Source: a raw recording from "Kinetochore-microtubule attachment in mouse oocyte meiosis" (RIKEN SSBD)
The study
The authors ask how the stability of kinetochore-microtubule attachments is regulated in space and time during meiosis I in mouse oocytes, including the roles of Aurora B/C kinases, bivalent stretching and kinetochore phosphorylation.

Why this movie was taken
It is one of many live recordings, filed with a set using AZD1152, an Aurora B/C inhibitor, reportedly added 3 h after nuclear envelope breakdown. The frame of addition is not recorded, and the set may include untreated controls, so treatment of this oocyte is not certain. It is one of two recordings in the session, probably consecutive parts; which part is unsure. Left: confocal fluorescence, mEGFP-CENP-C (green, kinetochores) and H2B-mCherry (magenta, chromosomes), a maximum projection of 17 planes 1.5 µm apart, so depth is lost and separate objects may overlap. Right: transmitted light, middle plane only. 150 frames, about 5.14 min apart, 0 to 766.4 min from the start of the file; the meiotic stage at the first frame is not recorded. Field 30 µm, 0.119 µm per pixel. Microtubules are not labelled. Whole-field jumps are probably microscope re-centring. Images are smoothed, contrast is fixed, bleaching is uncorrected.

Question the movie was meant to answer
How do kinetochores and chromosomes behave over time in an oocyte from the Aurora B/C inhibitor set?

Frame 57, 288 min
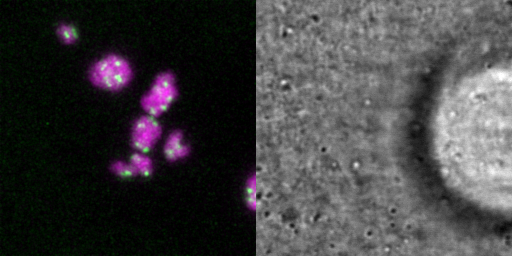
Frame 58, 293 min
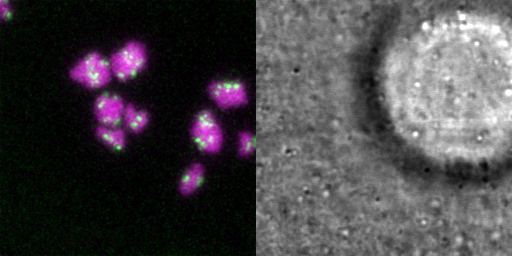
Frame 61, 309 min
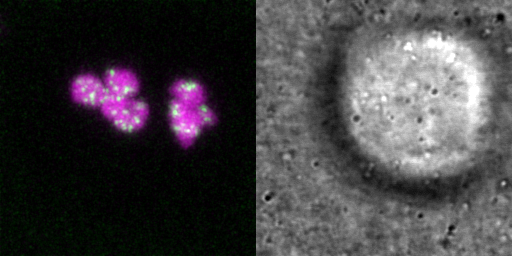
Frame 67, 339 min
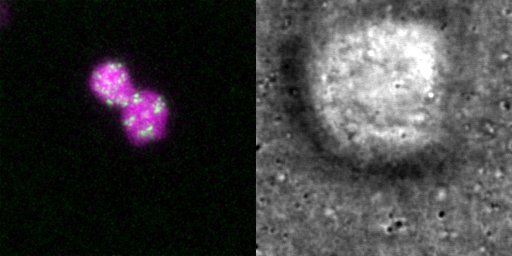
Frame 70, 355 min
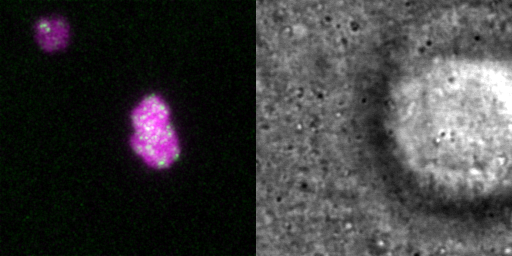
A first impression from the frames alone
Chromosome groups merge like viscous droplets: contact, neck, dumbbell, ovoid, rounded body. Seen: separate rounded groups at 293 min become a chain by 324 min, a dumbbell at 339 min, an ovoid at 355 min and a compact body by 370 to 391 min, with CENP-C dots scattered throughout. Inference: neck widening followed by rounding is what adhesive or surface-tension-like forces would give; a contracting microtubule or actin focus could look similar. M-phase chromosomes are normally kept apart by a surface coat that includes Ki-67, so self-rounding of a bivalent set in meiosis I would be notable. It reverses later, from about 478 min, so the bonds are not permanent.

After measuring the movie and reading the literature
Chromosome clumps merge, but not like droplets
In one mouse egg cell from a set linked to an Aurora kinase inhibitor, scattered chromosomes gathered through a chain and a dumbbell into one main compact lump for about two hours and then came apart, but the flattened images do not show the one-way rounding expected of a fusing drop, and what drives it is untested.

The gathering is real in one oocyte; the droplet reading is not supported, and its decisive tests (z-stack, microtubule and actin labels or drugs, Ki-67) could not be run.

Bivalents scatter through the cytoplasm during the first hours, and two multi-bivalent groups exist by about 149 min. Between 293 and 345 min groups draw together into a chain and a dumbbell, then an ovoid and a compact body lasting to about 463 min. Solidity of the largest body rises from 0.73 to 0.97 and aspect ratio falls from 3.21 to 1.21. Clipping is slight and no repeated frames were flagged.

Three measurements go against fusion of passive drops. Merging drops should widen as they shorten; here the long axis falls from 12.8 to 8.0 µm while the short axis stays near 6.1-6.5 µm. Rounding should not undo itself; aspect ratio returns to 1.57 at 427 min and again at 453-463 min, when a dumbbell reappears, while a small isolated body keeps its area. A ball touching the chain at 319 min is apart at 324 min and later appears to leave the imaged depth. One measurement favours fusion: a single 15 min decay fits frames 67-80. But rotation or stacking in a maximum projection would give that decay and the fixed short axis too, so the dumbbell-to-ovoid step may be partly a projection effect.

The lump begins to open at 468-478 min. Cytoplasm beside it is then granule-poor in 7 of 7 frames from 484 to 514 min (ratio 0.57-0.79), against 0.86-1.18 in 22 frames while compact. I infer a late spindle. This proxy is weak: it is also low in some earlier frames, is absent at frame 94, and misses many later frames in which bivalents look stretched. Afterwards a lobe at the cell edge comes and goes and one nucleus-like body forms, as published Aurora B/C disruption would predict; treatment here is unproven.

The best reading, at about 0.5, is incomplete gathering of sticky bivalents by cytoskeletal forces in an oocyte with a late spindle. None of the three other oocytes shows chain, neck and rounding. Two of three reach a single body by other routes: L15 is looser and larger, L4 compacts after a long stretched stage. L14 is too early to test.

The nearest paper opened, PMC10014578, reports actin- then microtubule-driven clustering before spindle assembly in human and pig oocytes, and says mouse oocytes do not do this. PMC4501430 shows clumped chromosomes in mouse oocytes under PLK1 inhibition. The source abstract does not mention merging; its full text was not available. What may be new is one mouse example of late gathering and release.

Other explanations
A. Passive viscous coalescence (the reader's view), about 0.12. For: neck fills, aspect ratio decays with a 15 min time constant, lobes become smooth. Against: two shape rebounds, no widening of the minor axis, a ball that leaves, and gathering across gaps before contact.
B. Mainly projection (lobes rotating or stacking in depth), about 0.2 as the main cause of the dumbbell-to-ovoid step. For: constant minor axis; area falls to 40 and returns to 50 µm²; body orientation changes by tens of degrees; another ball visibly moves in depth. Against: the lump stays one object for more than 100 min and opens from one place.
C. Gathering by remnant nuclear lamina or membrane, about 0.05: reported in porcine oocytes without actin and microtubules. Against: chromosomes had already been scattered for nearly 300 min.
D. Premature exit-like stickiness (Ki-67 collapse), about 0.1: Ki-67 promotes clustering at exit in human cells. Against: chromosomes individualise again before the cytokinesis attempt and nucleus formation. Untested here.

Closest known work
PMC10014578 (opened in passages), the nearest: human and porcine oocytes gather chromosomes into one compact cluster after envelope breakdown and before spindle assembly, first by actin, then microtubules, with a slower lamina-linked coalescence. Same: cluster first, spindle later. Differs: it says mouse oocytes do not form such a cluster because they assemble a spindle rapidly; here the species is mouse, gathering comes about 5 h into the file, and a drug is likely. Left as new: at most one mouse example.
PMC4501430 (opened in passages): in mouse oocytes PLK1 inhibition delays chromosome individualisation and leaves chromosomes clumped at the ends of monopole microtubules; rare controls form transient monopolar spindles. Same: mouse, clumped chromosomes with disturbed spindle assembly. Differs: no scatter-then-gather in the passages read.
PMC8786303 (review, opened in part): Ki-67 keeps mitotic chromosomes apart, its loss makes a contiguous mass, and clustering occurs at exit. Differs: mitosis, human cells.
PMC3937256 (opened in passages): Aurora B/C disruption in mouse oocytes gives misaligned chromosomes and retracted polar bodies. Same: later outcome. No merging in the passages read.
Not opened, abstracts only: PMC6080919 (starfish actin collects scattered chromosomes); PMC8102010 (Aurora A loss in mouse oocytes).

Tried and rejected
Repeated frames (none flagged) and saturation (minor). One-way viscous relaxation: one exponential fits frames 67-80, but the constant minor axis and rebounds at frames 84 and 89-91 reject it. Volume by revolution about the long axis falls from 238 to 171 µm³ and returns to 217 µm³, so no viscosity-like number can be given. CENP-C counts as a mass check: dots overlap. L15 as a replicate of the compact lump: looser and larger, so not counted. Granule texture as a spindle proxy: weak support only. Whole-field RMS spread: limited, as chromosomes leave the field and depth range. A search for Ki-67 in oocyte meiosis gave no direct match.

